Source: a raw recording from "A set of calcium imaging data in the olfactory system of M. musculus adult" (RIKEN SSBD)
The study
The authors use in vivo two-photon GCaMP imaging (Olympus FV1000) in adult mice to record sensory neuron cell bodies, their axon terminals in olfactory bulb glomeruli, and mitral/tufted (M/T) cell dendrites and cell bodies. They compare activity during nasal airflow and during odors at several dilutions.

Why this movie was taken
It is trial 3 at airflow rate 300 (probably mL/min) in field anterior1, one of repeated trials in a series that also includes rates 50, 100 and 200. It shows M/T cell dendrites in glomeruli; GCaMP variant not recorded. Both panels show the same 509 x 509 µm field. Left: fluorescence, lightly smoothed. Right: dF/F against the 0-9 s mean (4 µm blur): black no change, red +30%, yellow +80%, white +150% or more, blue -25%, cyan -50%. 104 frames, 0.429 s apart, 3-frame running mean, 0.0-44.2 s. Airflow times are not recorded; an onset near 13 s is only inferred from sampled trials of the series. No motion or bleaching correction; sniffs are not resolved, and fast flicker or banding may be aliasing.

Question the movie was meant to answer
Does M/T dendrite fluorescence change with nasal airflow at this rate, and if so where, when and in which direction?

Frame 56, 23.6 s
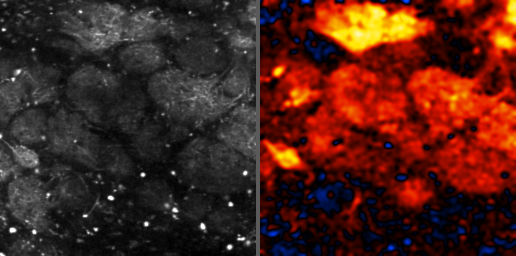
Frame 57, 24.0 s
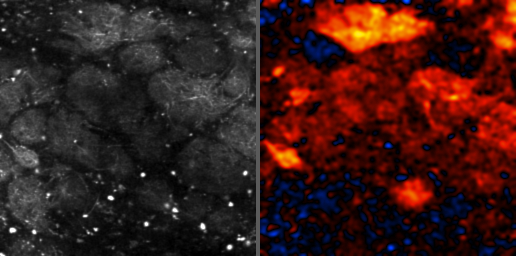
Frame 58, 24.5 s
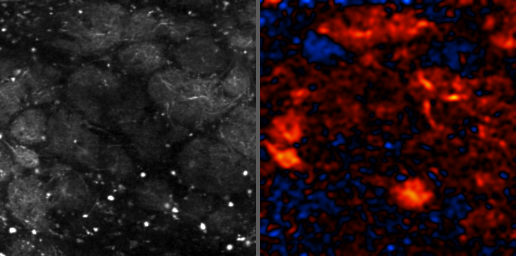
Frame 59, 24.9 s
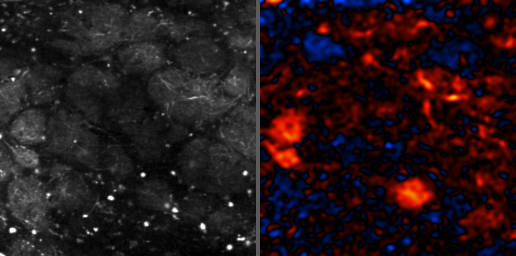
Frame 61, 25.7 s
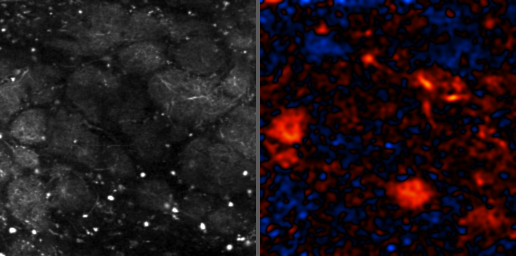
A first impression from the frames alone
A glomerulus largely bypassed by airflow becomes the most active tuft after the shared response collapses, and stays active for about 20 s. Seen: this tuft gains only about 10% while adjacent tufts exceed 100%. It starts rising at 23.6 s, as its neighbours fall, peaks near 48% at 29.6-31.3 s, and is still about 14% up near the end. Summary notes: the late rise recurs in the repeat trials. At rate 50 it waits until about 24 s although its neighbours were already quiet by about 18 s. Inference: this looks like a prolonged response to airflow ending rather than simple release from active neighbours. The slow build to a peak 6-7 s after the collapse is too slow for one rebound spike followed by GCaMP decay. Delayed odor arrival or changed breathing after the stimulus could mimic it.

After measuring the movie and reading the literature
A quiet smell-map unit becomes active late
In this mouse's smell-processing center, one cluster of output-cell branches barely responds while its neighbors light up, presumably to air through the nose, then becomes active about ten seconds later and fades over roughly 20 seconds, in all six recordings checked.

The decisive test is missing: no movie varies flow duration and no valve or breathing trace exists, so a response to airflow ending is inferred, not shown.

What is seen is solid. Most mitral/tufted tufts in this field brighten at about 13 s and, at high rate, collapse together near 23.6 s. One left-edge glomerulus gains at most 19% at onset and 10% or less from 18.9 to 23.2 s, then rises: 46% at 24.9 s, a peak of 74% at 31.3 s, 19% at the end (linearized; 48% on the display scale). Drift is at most 0.3 pixel and nothing comparable occurs before flow. Display gamma does not create it, and the running mean only blurs timing by about 0.4 s.

The late rise recurs in 6 of 6 movies, with peaks of 60-74% at rate 300, 64% at 200, 35% at 100 and 30% at 50. The tuft is not alone: the lower-right tuft is also quiet during flow and late-active in 6 of 6, the rosette tuft in 2 of 6. The lower-middle tuft, active during and after flow, exceeds it in linearized late mean in 4 of 6 movies. The during-flow signal may be scattered light, so mild suppression could be hidden.

Timing divides the evidence. Onset lies within about 1 s of the collapse in 4 of 6 movies. At rate 50, 12 of 13 other sampled tufts were quiet by 18-20 s, yet this one waited until about 24.5 s, which argues against simple release from them. It also overshoots its pre-flow level, and shared tufts empty too fast for indicator decay to explain 20 s of signal. Against this, at rate 100 a small rise begins at 22.3 s, before the collapse, and the main rise comes about 2 s after it. At rate 50 the lower-right tuft rises slightly early, and no field-wide step marks flow end.

I put an OFF-type response at about 55%, with a delayed response independent of flow end at about 25%. Inhibitory rebound, residual odor and altered breathing remain open as mechanisms. Rebound has support at rate 300, where two late tufts dip during flow in 3 of 3 movies. The reader's argument from slow build is weaker, since about two thirds of the peak comes in the first 1.7 s at rate 300.

The record carries no paper; Iwata et al. 2017 is the probable source but was not readable. The nearest paper opened, PMC3578271, already reports sparse OFF glomerular signals at odor end with duration controls. A long-lasting, repeatable late M/T signal with airflow as likely stimulus is what remains: a new case of a known kind.

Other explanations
1. Release or rebound from lateral inhibition, possibly with recurrent activity: about 40% as a contributor. FOR: at rate 300 lower-right (-9 to -11%) and rosette (-5 to -12%) dip during flow in 3 of 3 movies, then rise to +26-29% and +10-18%; T's true level may be hidden by scatter; at rate 50 lower-middle stays near 68% until about 23 s and falls as T rises. AGAINST: T's rate-50 timing relative to the other 12 tufts; lower-right is not suppressed at rates 50-100 (+9 to +13%) yet is late-active.
2. Peripheral cause after flow slows or stops (residual, desorbed or retronasal odor, pressure relief): about 30% as the drive. FOR: slow ramp, long duration, repeatable glomerulus identity, larger at higher rates. AGAINST: fast first phase at rate 300; no input imaging or odor record.
3. Changed breathing after the stimulus: about 20%. FOR: offset sniff bursts are documented in awake mice. AGAINST: most flow-responsive tufts stay at baseline then. No breathing trace; unknown whether breathing reaches this nose.
4. Delayed response at roughly 10-12 s after onset, independent of flow end: about 25%. FOR: all movies share one timing; at rates 100 and 50 onset departs from the collapse by 1-2 s or more. AGAINST: sharp coincidence in 4 of 6.
5. Drift, bleaching, bleed-through, averaging, gamma or noise: below 2%.
Rivals 1-3 are mechanisms that overlap with an OFF response, so figures do not sum to 100%.

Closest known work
NEAREST OPENED: PMC3578271 (Homma et al. 2013). OFF cells around mouse glomeruli respond at odor end, with duration controls; 2% of 91 responding glomerular regions were OFF and 11% inhibited; the authors favor a glomerular-network origin. Same: sparse OFF glomerular signals. Differs: odor not airflow, synthetic dye mainly in juxtaglomerular cells, described as transient. Left as new: an approximately 20 s, repeatable, rate-related late signal in M/T tufts with airflow as the likely stimulus, not yet shown to track flow end.
PMC4219419 (opened): mitral cells occasionally show off-responses; none in almost 1000 external tufted cell-odor pairs. Differs: odor, cell bodies.
PMC8059884 (opened): glutamate onto M/T dendrites shows slow rises and slow returns after odor offset, so input alone can be prolonged. Differs: odor; no purely post-stimulus glomerulus in the passages read.
PMC3610170 (opened): M/T glomerular imaging; offset sniff bursts can cause apparent offset responses in awake mice.
PMC6597857 (opened): some tufted and few mitral cells are suppressed by clean-air inhalation; no 20 s post-flow activity in the passages read.
PMC12506969 (opened): airflow discrimination and bulb inhibitory interneurons; passages read show no OFF glomeruli.
PMC8691435 (opened): honey bee clean-air responses; background only.
PMC6596515 (Wu et al. 2017, airflow patterns in the bulb): relevant but not in the open collection, unread.
PMC3027679 and PMC3398873 (abstract openings only): nasal flow rate alters rat bulb odor responses.

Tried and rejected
Drift, duplicated frames, saturation: excluded. Light from the small neighbor: rejected for the late rise, retained for the during-flow gain. Dark-pixel scatter correction: -10% in T at rate 300 but probably overcorrected, not used. Population step as a flow-end marker: works at 100-300, fails at 50. Strict timing to the collapse in every movie: rejected; fixed thresholds give 4 of 6. My earlier onset of 25.3 s at rate 100 came from a noise-based threshold and missed the small 22.3 s rise. Display gamma as cause: rejected. Rate dependence: suggestive only, n=1 at each lower rate; trial order unknown. Shared bumps in late traces: not pursued, aliasing possible.

